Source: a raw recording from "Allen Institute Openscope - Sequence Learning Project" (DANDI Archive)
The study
Head-fixed mice on a running wheel passively watched three 2 s greyscale natural movie clips (A, B, C) while a multi-plane two-photon microscope imaged four visual cortical areas at two depths each. Random-order sessions came before and after training in the fixed order A-B-C. The collection was made to ask whether cortical neurons come to predict a learned sequence, and whether this is common to several areas.

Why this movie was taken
It is one excerpt of many, not chosen for its content. Awake female mouse 686385 (164 days, Cux2-CreERT2;Camk2a-tTA;Ai93), with two earlier training sessions on record, is 41 min into training, repeats 414-424 of 500. One plane of posteromedial visual cortex (PM), 175 µm deep. GCaMP6f in upper-layer excitatory neurons brightens when a cell fires. Left: fluorescence, fixed contrast. Right: dF/F against each pixel's median in this clip, 0% black to +73% white, so steady brightness does not show; flickering speckle is noise. 142 frames over 59.26 s, about 0.42 s apart, each averaging 4 raw frames; pixels 1.21 µm. Clips run back to back: A starts at 0.8 s and every 6 s after, B at 2.8 s, C at 4.8 s. Mean running speed was 1-3 cm/s in 0-9 s and 1-4 cm/s in 21-27 s, otherwise about 0. Motion-corrected by the authors; bleaching uncorrected.

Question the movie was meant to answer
Does activity in this field change over time, in which places, and does it bear any relation to the clips, their order or running?

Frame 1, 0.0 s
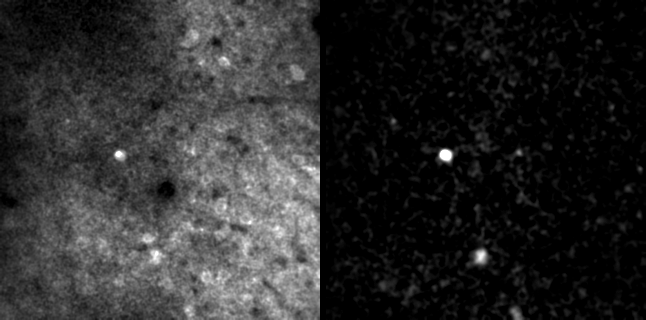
This plane cuts through layer 2/3 of PM, a higher visual area, where excitatory neurons combine input from primary visual cortex with local recurrent and feedback signals, the latter shaped by arousal and movement. When such a neuron fires, calcium enters through voltage-gated channels and GCaMP6f brightens within a fraction of a second, then fades over roughly a second as calcium is cleared. Each frame therefore reports recent spiking, not single spikes. The experiment asks whether these cells follow particular clips, their learned order, or running.

At this moment, late in a clip C and with the mouse walking slowly, activity is sparse, as is typical of upper layers. One compact soma, about 75 µm up and to the left of the dark round profile that is probably a blood vessel in cross-section, is far above its own median (about +170%), so it has probably just fired a burst. A second cell nearer the bottom of the field is moderately active, and a third, at the bottom edge, weakly so. Several bright cells toward the upper right barely register in dF/F, so their brightness is close to their usual level, perhaps from high indicator expression or resting calcium. The diffuse glow is mostly unresolved neuropil. One frame cannot link these cells to clip C or locomotion; repeats must show that.

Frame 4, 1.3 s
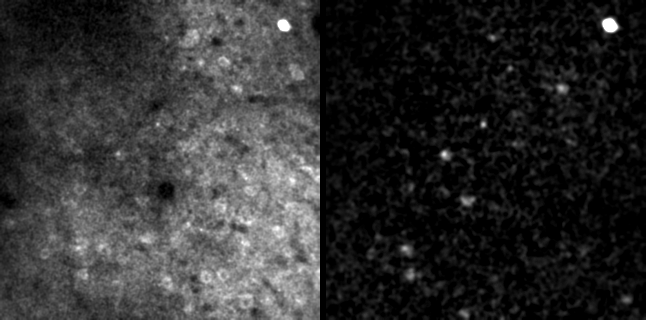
The active set in PM turns over within about a second, as different layer 2/3 neurons fire in turn. The soma that was brightest at 0.0 s stays high through 0.8 s (about +155%), then falls steeply to about +55% by 1.3 s as calcium is cleared; it must have kept spiking past the first burst to hold its level that long. The cell below it fades by 0.4 s, and a neighbour closer to the bottom edge flares at 0.4 s and is back near baseline by 0.8 s, consistent with only a few spikes.

The strongest response begins in the upper right corner: a neuron indistinguishable from neuropil at 0.4 s is intensely bright at 0.8 s and still so at 1.3 s, suggesting sustained, strong firing. Its onset falls around the C-to-A switch, so it could be driven by clip A's first images, anticipate them, or fire spontaneously during the slow walking. Averaged frames cannot time it against the switch, and one cycle cannot decide. Several other somata brighten weakly at 1.3 s, one of them at the vessel's edge.

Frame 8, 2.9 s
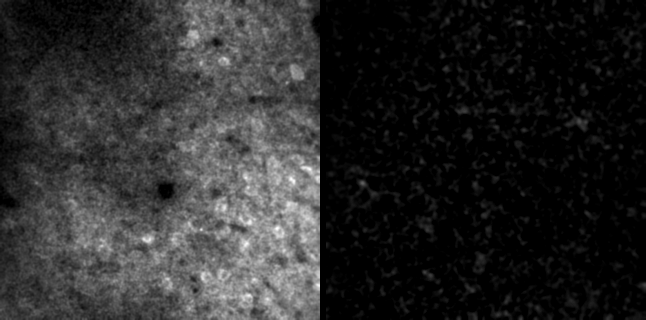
PM's layer 2/3 cells pass activity on through the second half of clip A, then the visible population falls nearly silent around the switch to B. The strongly firing upper-right neuron declines by 1.7 s, is faint at 2.1 s and lost in the background by 2.5 s, as expected when firing stops and calcium is pumped out. A different soma, touching the vessel's left side, is already rising at 1.3 s, peaks at 1.7 s (about +70%) and is nearly back by 2.1 s. It lies some 60 µm from the cell that was bright at 0.0 s, which stays at baseline, so this is new firing by another neuron and not a second bout.

At 2.1 s two other cells flare below and to the right of the vessel, one with a short process that is probably a proximal dendrite. Both have largely faded by 2.5 s, suggesting a few spikes each.

By 2.9 s no soma stands out and the field-wide glow has dropped by about 3% from its level in mid-A. The plane has not shifted, so the drop probably means weaker activity in the surrounding dendrites and axons. Slow walking spans this period on average, so it alone does not readily explain the lull. Later A-to-B switches will test whether it recurs.

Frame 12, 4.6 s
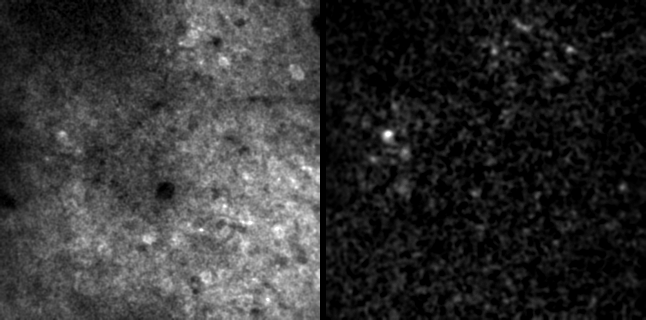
PM's layer 2/3 stays quiet through the first half of clip B: no soma fires conspicuously from 2.9 to 3.8 s, so the lull that began near the A-to-B switch lasts over a second. Then the whole neuropil lights up. Its glow climbs by about 6% between 3.8 and 4.6 s, with a slope that scales with how much indicator each part of the field holds, so the signal probably comes from many dendrites and axons becoming active together. That is the kind of broad input a stretch of images in B could bring, although arousal during the slow walking could do the same.

By 4.6 s, a compact soma well left of the vessel is far above its median (about +75%), after showing no signal one frame earlier. This abrupt rise fits a spike burst, and a weaker spot just below it is probably another cell starting to fire. The steady cells and vessels keep their usual pattern and position, so neither the lull nor the flare needs a change of focus to explain it. The flare falls late in B, just before C, but only later repeats can show whether it is tied to either.

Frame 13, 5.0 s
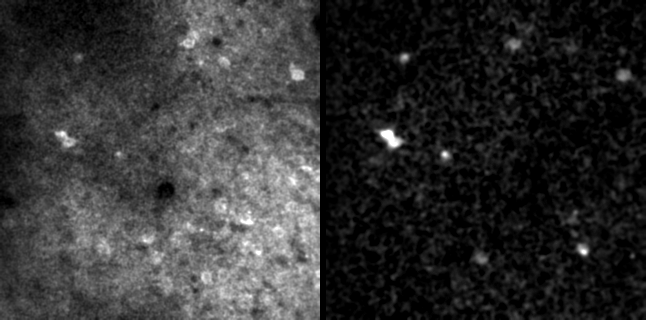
PM's layer 2/3 leaves its lull as several scattered neurons become active together around the B-to-C switch at 4.8 s, on top of a neuropil glow that is still raised. The soma left of the vessel brightens further, so it is probably still spiking, and a second bright body now touches it. This is probably a neighbouring soma that began firing within the last frame, though a thick dendrite of the first cell is possible. Compact cells between this pair and the vessel, toward the upper left and at lower right also rise, while two usually bright upper-right cells and one near the bottom rise modestly.

The plane is steady from the last frame to this one, so these rises are better read as calcium than as cells coming into focus. Because the first soma's rise was already visible at 4.6 s, C's first images are unlikely to have started it; late-B images, anticipation of C, or arousal during walking remain possible. The later cells could be responding to C onset, or sharing in the same broad input that lifted the neuropil, and one switch cannot separate these.

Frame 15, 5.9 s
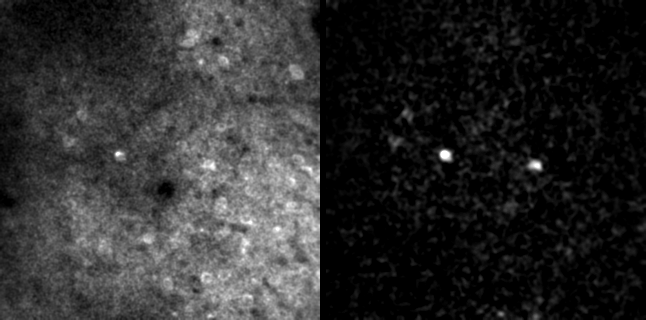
PM's layer 2/3 activity narrows to fewer cells and passes to new ones as clip C runs to about its midpoint. The two touching bodies left of the vessel fade separately: the upper-left one is already weaker at 5.5 s while its partner is still bright, and both are almost gone by 5.9 s. This staggered decline favours two neighbouring neurons over a soma and its dendrite. The scattered cells that rose around the B-to-C switch are also near baseline by 5.9 s, so they probably fired only briefly.

The compact soma between the pair and the vessel instead climbs from 5.0 to 5.9 s, suggesting continued firing that adds calcium faster than it is cleared. It lies where the brightest cell of 0.0 s lay, when the previous clip C was at nearly the same point, so one neuron may be returning to the same images. To the right of the vessel, another neuron lights up only at 5.9 s, about 1.1 s into C. Such staggered onsets could reflect cells preferring different images within C, but also spontaneous turnover. A slight change of focus may exaggerate the pair's steep drop.

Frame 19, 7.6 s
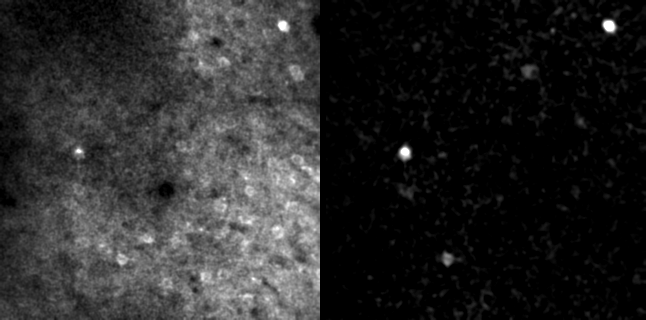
PM repeats part of its earlier pattern: what appears to be the same upper-right neuron fires strongly again at the C-to-A switch, one full cycle later. It is silent at 6.3 s, faint at 6.7 s, then intensely bright at 7.1 and 7.6 s. A second occurrence at this phase makes chance firing less likely and favours a link to A's opening images, though anticipation remains possible: the faint 6.7 s rise sits at the 6.8 s switch, too close for averaged frames to say which came first. Slow walking accompanied both occurrences, so a purely visual drive is unproven.

Meanwhile, the soma between the earlier pair and the vessel stays active through late C, then fades by 7.1 s and is nearly gone by 7.6 s. As it fades, a compact soma farther left, just below the earlier pair, fires abruptly. The neuron right of the vessel is already at baseline by 6.3 s, implying a brief burst. Weaker flares lower in the field look like short, sparse firing.

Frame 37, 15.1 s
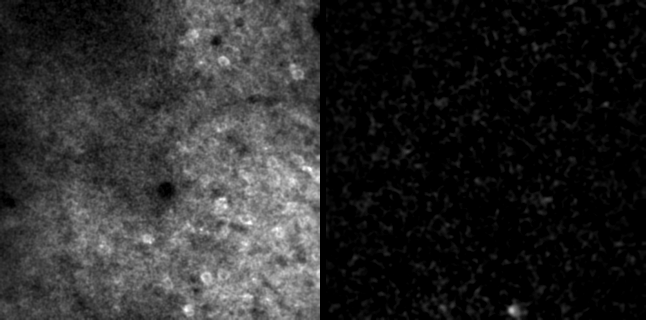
Two PM layer 2/3 neurons now fire again during clip A with the mouse essentially still, so walking is not needed for their activity. At 13.9 s, about 1.1 s into A, the upper-right neuron is bright for a third consecutive A, though less intensely than at 7.6 s, as if declining from an earlier burst. The soma below the earlier pair is also high, at the same place and similar phase as at 7.6 s. This favours visual drive by A's images, although order-dependent prediction is not excluded because A always follows C here.

Between these events activity stays sparse: a cell right of the vessel flares at the A-to-B switch, and a far-left cell during B. A soma between the pair and the vessel is moderately active late in C, at 12.6 s, and is probably the one active in late C a cycle earlier. By 15.1 s, just into B, both A-active cells are back at baseline and only a bottom-edge soma stands out, so a near-silent period around the A-to-B switch may be recurring.

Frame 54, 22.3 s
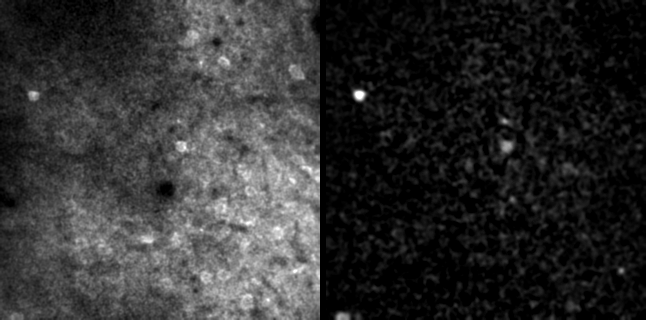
PM's layer 2/3 replays much of its sequence for another cycle, mostly with the mouse still. The touching pair glows moderately just as C begins at 16.8 s (about +25 to +35%), so it can respond at this switch without walking. A cell lower left of the vessel then bursts at 17.7 s, as it did more weakly at 11.3-11.8 s, both times 0.5-1.0 s into C. The soma between the pair and the vessel follows at 18.1-18.5 s, in late C once more. The upper-right neuron fires intensely at 18.9-19.3 s, right after the switch to A, and its moderate level at 19.8 s is simply the decay. The soma below the pair comes up behind it, peaking at 19.3 s.

These recurrences favour firing tied to particular images, although the fixed order still leaves prediction possible. Early B, at 21.0 s, is again nearly silent, strengthening the case for a recurring lull. By 21.9 s a cell low and to the right bursts for one frame, and by 22.3 s, late in B, a far-left soma is intensely bright and two cells above the vessel rise moderately. The neuropil glow rises with them, as it did late in B at 4.6 s. Walking resumes around now, so arousal may contribute.

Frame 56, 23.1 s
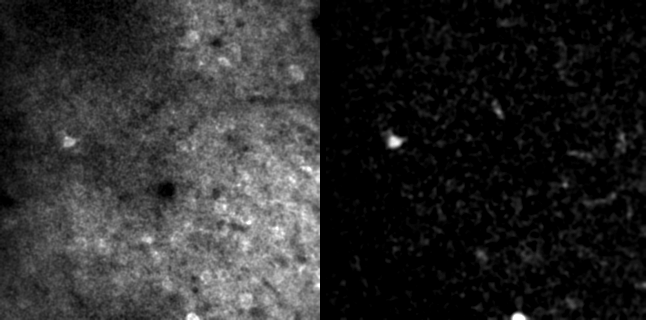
PM's layer 2/3 hands activity from a late-B group to another group around the B-to-C switch at 22.8 s. The far-left soma and the two cells above the vessel fall from clear signals to near baseline within one frame. The far-left cell loses about four fifths of its signal in 0.4 s, a rate that other neurons here reach when a burst ends, so brief firing is enough to explain it.

A soma left of the vessel rises at 22.7 s, then a body touching its lower right becomes much brighter at 23.1 s as the first fades. These appear to be the pair seen at 4.6-5.0 s, again firing around this switch and in the same order. Their offset supports two neurons. The first rise seems to begin before C's images, favouring late-B drive or anticipation. Walking accompanied both of these clear occurrences, and the pair was weaker at 16.8 s with the mouse still, so arousal may add to the response.

At the bottom edge, a strong soma also appears at 23.1 s; movement into view could contribute. Streaky signals on the right and softened cell outlines suggest slight tissue motion, so weaker rises there are doubtful.

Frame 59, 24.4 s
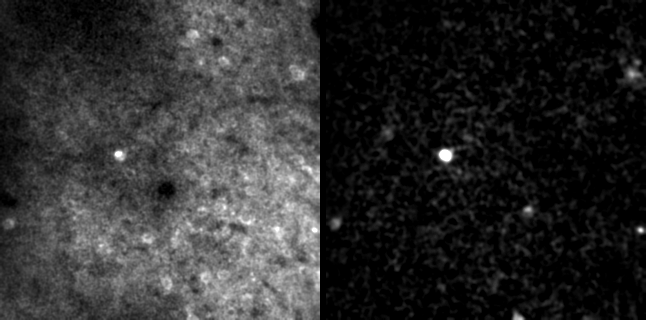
PM's layer 2/3 now narrows to one dominant neuron in the middle of clip C, apparently the soma between the earlier pair and the vessel, in its fifth C. It shows little at 23.5 s, 0.7 s into C, yet is intensely bright at 24.0 and 24.4 s. Such an abrupt onset suggests a strong burst, and the signal's persistence suggests continued spiking. Its fluorescence reaches about +170%, as in the two earlier walking cycles and above the +85 to +135% of the two cycles at rest, so walking may raise its gain. Because the cell also fired in C without walking, images within C are the likelier drive, with order-dependent prediction still possible.

The touching pair drops to near baseline by 23.5 s, as in the first cycle. The bottom-edge soma stays high through 24.0 s and weakens by 24.4 s; this gradual course favours real calcium over a brief movement into view. At 24.4 s a cell right of and slightly below the vessel rises moderately. It lies about 50 µm from the one active at 5.9 s, so a different neuron has fired at a similar point of C. Weaker signals appear at far left and upper right.

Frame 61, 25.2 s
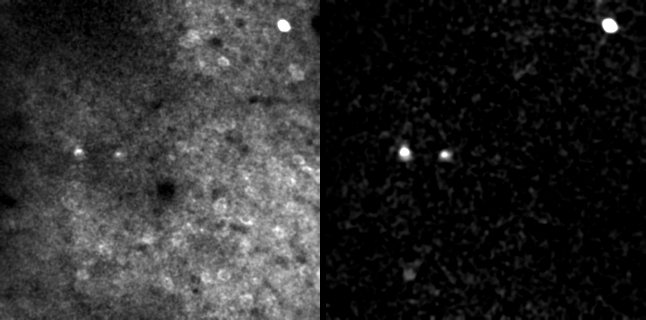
PM's layer 2/3 repeats its C-to-A handover in a fifth sampled cycle. The late-C soma between the earlier pair and the vessel stays strong at 24.8 s and is clearly weaker by 25.2 s, so its firing has probably slowed or stopped around the switch at 24.8 s. The upper-right neuron shows nothing at 24.4 s, is bright at 24.8 s and larger and brighter at 25.2 s, with faint radiating strands that are probably dendrites. The soma apparently below the pair follows, faint at 24.8 s and strong at 25.2 s.

The same order, upper-right neuron first and the soma below the pair after it, was seen at 6.7-7.1 s and 18.9-19.3 s; in the very first A the second cell barely rose. This supports drive by A's images or prediction of them; averaging still hides which side of the switch firing began. The upper-right cell has fired at or near full strength in every A so far, with and without walking, which argues against lasting adaptation. The bottom-edge cell and the cell right of the vessel are already near baseline at 24.8 s.

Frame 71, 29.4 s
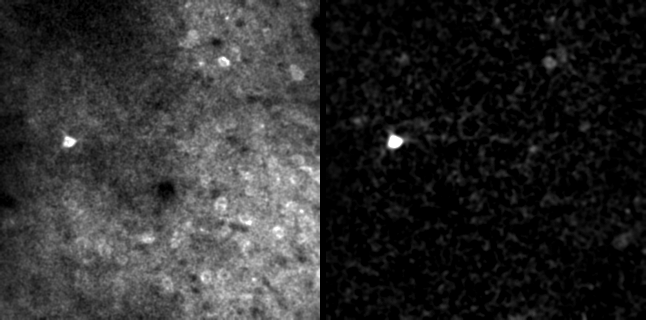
PM's layer 2/3 completes another A-to-C cycle, and several responses return after walking stops at about 27 s. The A-onset neuron at upper right and the soma below the pair are fading by 26.1 s, when a cell below and right of the vessel rises moderately. A lower-left neuron, weak since 25.2 s, then flares at 26.5 s, late in A, and is gone by 27.3 s. Early B is again nearly silent at 26.9-27.3 s.

About 0.9 s into B, at 27.7 s, an upper-field soma bursts to about +80% and is nearly gone one frame later. The same cell flared at 9.7 s, at the same point of B, so it may be a loosely reliable B responder. The far-left soma, probably the late-B cell from 22.3 s, follows at 28.2 s and weakens by 28.6 s.

At 29.4 s, 0.6 s into C, the lower-right member of the touching pair is intensely bright (about +140%), its strongest response so far, while its partner is silent. That independence confirms two neurons. With the mouse now still, it also weakens the arousal explanation raised earlier. This onset fits C's images, but averaging leaves anticipation possible.

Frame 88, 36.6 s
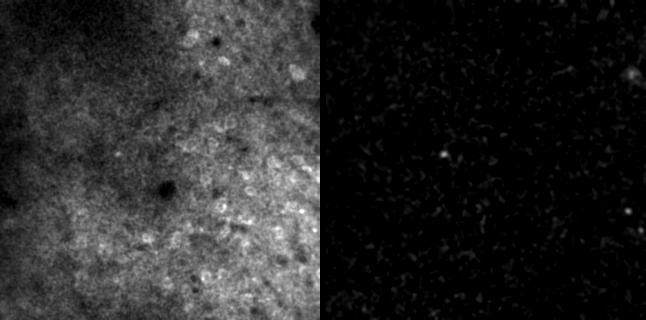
PM's layer 2/3 keeps both its late-C and its early-A responses with the mouse essentially still, while its less dependable cells drop out. The soma between the earlier pair and the vessel is active from 30.3 to 31.1 s and again at 36.1-36.6 s, 1.3-1.9 s into C. It peaks at about +60% and +85%, well below the +170% reached during walking at 24.4 s. This favours drive by C's images, with walking or the arousal that accompanies it changing the gain. A usually bright cell near the right edge, toward the top, also rises weakly at both times.

The upper-right A neuron is again intensely bright at 31.1 s, 0.3 s into A, still strong at 31.5 s and nearly gone by 31.9 s. The soma below the pair rises with it to about half its best size, and the lower-left neuron follows weakly at 32.4 s, so A's order survives. By contrast, the far-left soma does not fire in B, and neither member of the pair stands out at 34.9 or 35.3 s, where one was intense a cycle before. Instead, cells low in the field flare between 33.6 and 35.3 s, the strongest just after C begins at 34.9 s, without an established link to the clips.

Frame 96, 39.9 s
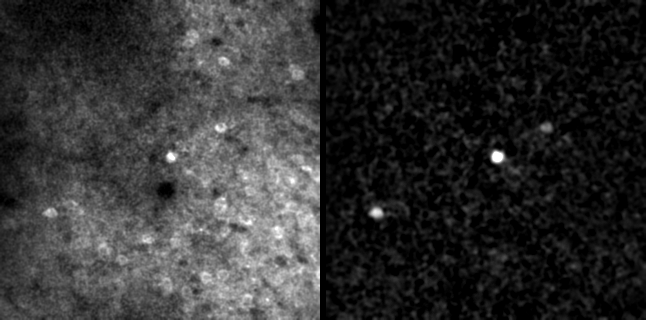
PM's layer 2/3 replays its C-to-A handover and much of clip A's sequence with the mouse still. The late-C soma fades as A starts at 36.8 s. The upper-right neuron, silent at 36.6 s, is intensely bright at 37.0 and 37.4 s, moderate at 37.8 s and nearly gone by 38.2 s. The soma below the pair follows, already partly up at 37.0 s and at its peak at 37.4-37.8 s. The lower-left neuron then flares at 38.2 s, probably the late-A cell from 26.5 s. Three cells thus take over from one another in the same order as before.

Early B is nearly silent again at 39.5 s. By 39.9 s, 1.1 s into B, a soma just above the vessel bursts, and another fires toward the left edge. That second cell lies well below the far-left soma of 22.3 and 28.2 s, which stays at baseline, so late B has drawn in different neurons this time. The neuropil glow also climbs by about 6% from 39.1 s, as it did in late B at 4.6 s, and here the mouse is not walking, so locomotion is not needed for that broad rise.

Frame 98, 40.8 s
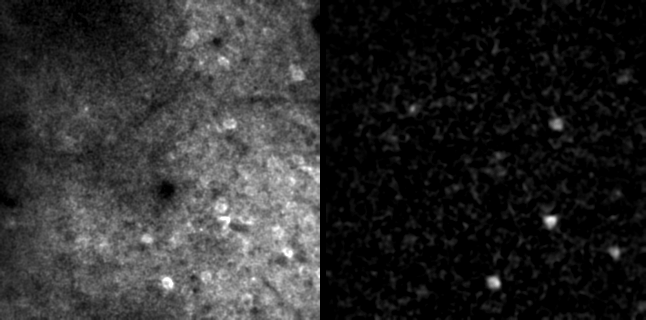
PM's layer 2/3 hands activity from its late-B cells to a different group by the B-to-C switch at 40.8 s, with the mouse not walking. The soma toward the left edge that fired at 39.9 s is nearly gone by 40.3 s, while the usual far-left late-B cell rises only weakly, so it has been much less responsive in the last two cycles. The soma above the vessel stays intense at 40.3 s, suggesting continued spiking, then falls to a small residue (about +18%) by 40.8 s.

That drop, to about a sixth in 0.4 s, is close to the pace at which other bursts end here, so the cell probably just stopped firing. Steady cells and vessels keep their usual pattern, which argues against a shift of focus. The four cells now brighter (right of and below the vessel, at lower right, and at upper right beside the one active at 39.9 s) are therefore probably firing. The one below the vessel also burst at the previous B-to-C switch, at 34.9 s, but it has fired at other phases too, so none can yet be credited to C or its anticipation. The touching pair, often active around this switch, does not stand out.

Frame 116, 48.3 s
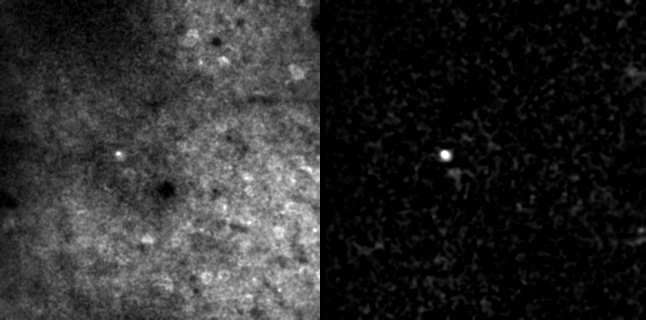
PM's layer 2/3 replays its C-to-A-to-C sequence again with the mouse essentially still. The late-C soma is active from 42.0 s and peaks at 42.5 s (about +90%), then the upper-right neuron fires intensely at 42.9-43.3 s, right after A begins, with the soma below the pair rising only weakly (about +35%). A lower-left soma, likely the late-A cell, follows at 44.1-44.6 s. B then holds only small events: the upper-right neuron and the bottom-edge soma flicker at 45.4 s, and the late-B cells stay quiet.

At 47.1 s, 0.3 s into C, only a soma near the bottom left corner rises modestly. The pair is again absent or nearly so around this switch, as in the two cycles before, so its response looks unreliable. None of the four cells from 40.8 s returns, weakening their link to C onset.

By 48.3 s, 1.5 s into C, the late-C soma is strongly active, so walking is not needed to drive it. Yet its fluorescence reaches about +110%, against +150 to +170% in all three walking cycles and at most +137% in the rest cycles so far, which supports a gain effect of walking or arousal. This regularity fits image drive and learned prediction equally.

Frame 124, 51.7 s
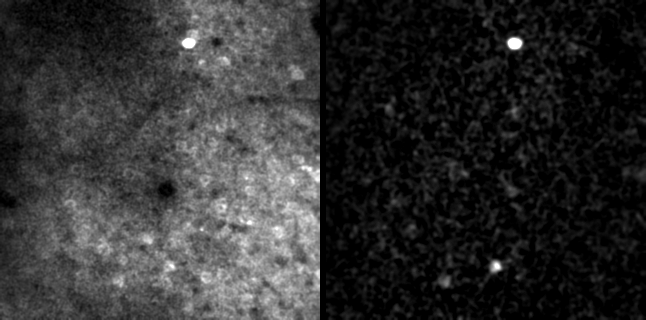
PM's layer 2/3 replays clip A's order again with the mouse still, then a different neuron bursts in B. Around the C-to-A switch at 48.8 s, the late-C soma is fading as the upper-right A neuron starts to rise. That neuron peaks at 49.2 s, somewhat below its usual level, and is nearly gone at 49.6 s. The soma below the pair follows, stronger at 50.0 than at 49.6 s, and the lower-left late-A neuron flares at 50.4 s. Brief flares right of the vessel look less tied to phase.

No soma stands out at 51.3 s, 0.5 s into B, so the early-B lull recurs. By 51.7 s, one upper-field soma, at baseline a frame earlier, is intensely bright, consistent with a strong burst. It is not the cell that burst just above the vessel at 39.9 s, which lies well over 100 µm away and stays at baseline. It is the soma that burst at 27.7 s and flared at 9.7 s, each time 0.9 s into B. Three events at one phase favour B's images or learned order over chance, though it has been silent in most other Bs. A second soma low in the field fires more modestly, and the neuropil glow rises slightly, as in other late Bs.

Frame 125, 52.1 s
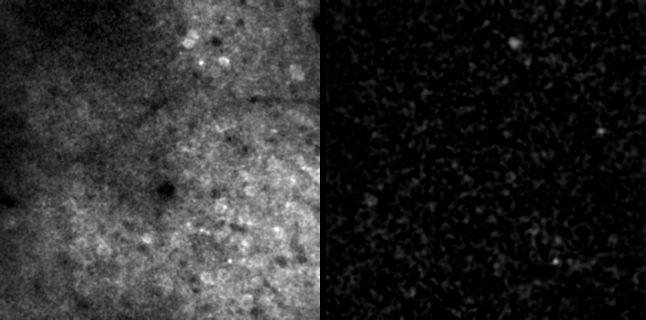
PM's layer 2/3 falls back towards quiet midway through clip B, 1.3 s in, with the mouse still. The upper-field soma has probably stopped or greatly slowed its firing: it drops from about +85% to +36% in one frame, while the low-field soma loses its signal. Calcium clearance after a short burst explains this well. Some cell outlines look slightly different in raw fluorescence, so a small focus change may have steepened both falls.

The cell's earlier events, at 9.7 and 27.7 s, also lasted about a frame and had largely decayed by the same point of B. It therefore behaves as a brief, well-timed responder that fires in only some repeats, which fits a loosely reproducible response to B's images better than a drifting one.

The far-left cell, often seen at about this phase, shows no clear burst, so it may be late or missing this repeat. The field-wide glow falls back by about 2%, probably because activity in the neuropil eases as the burst ends.

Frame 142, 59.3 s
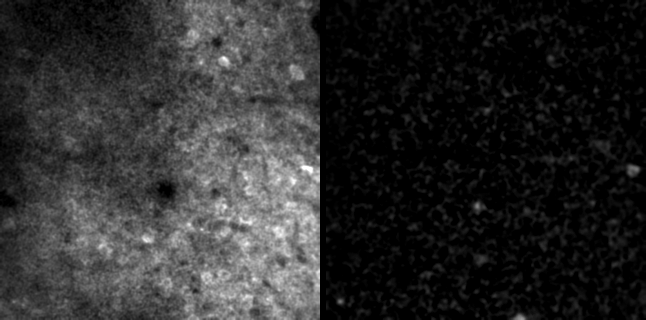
PM's layer 2/3 replays its sequence once more with the mouse still, while early C shows a likely, if moody, member. At 53.4 s, 0.6 s into C, a bottom-edge soma is bright (about +60%), and it rises again at 59.3 s, 0.5 s into C (about +30%). It was also active early in C at 11.3, 23.1-24.0 and 41.6 s, so it probably favours these images, though it flickered 0.6 s into B at 21.4 and 45.4 s too. The bottom-edge cell seen at 15.1 s was a neighbour about 10 µm away. A weak body beside the touching pair also glows at 53.4 s, but it sits slightly off both members, so it may be a third cell or a process. The pair is not evident at 59.3 s.

The late-C soma peaks at 54.2 s (about +120%) and fades by 54.6 s, when the bright cell near the right edge recurs. The upper-right neuron and the soma below the pair fire at 55.1-55.5 s, early in A. Cells at the far-left edge at 56.7 s and lower left of the vessel at 58.0 s look less phase-locked.

Overall, the strongest changes occur in scattered single neurons. Several follow clip phase without needing running, most reliably in late C and early A. A fixed order cannot separate image drive from learned prediction; the random-order sessions must.

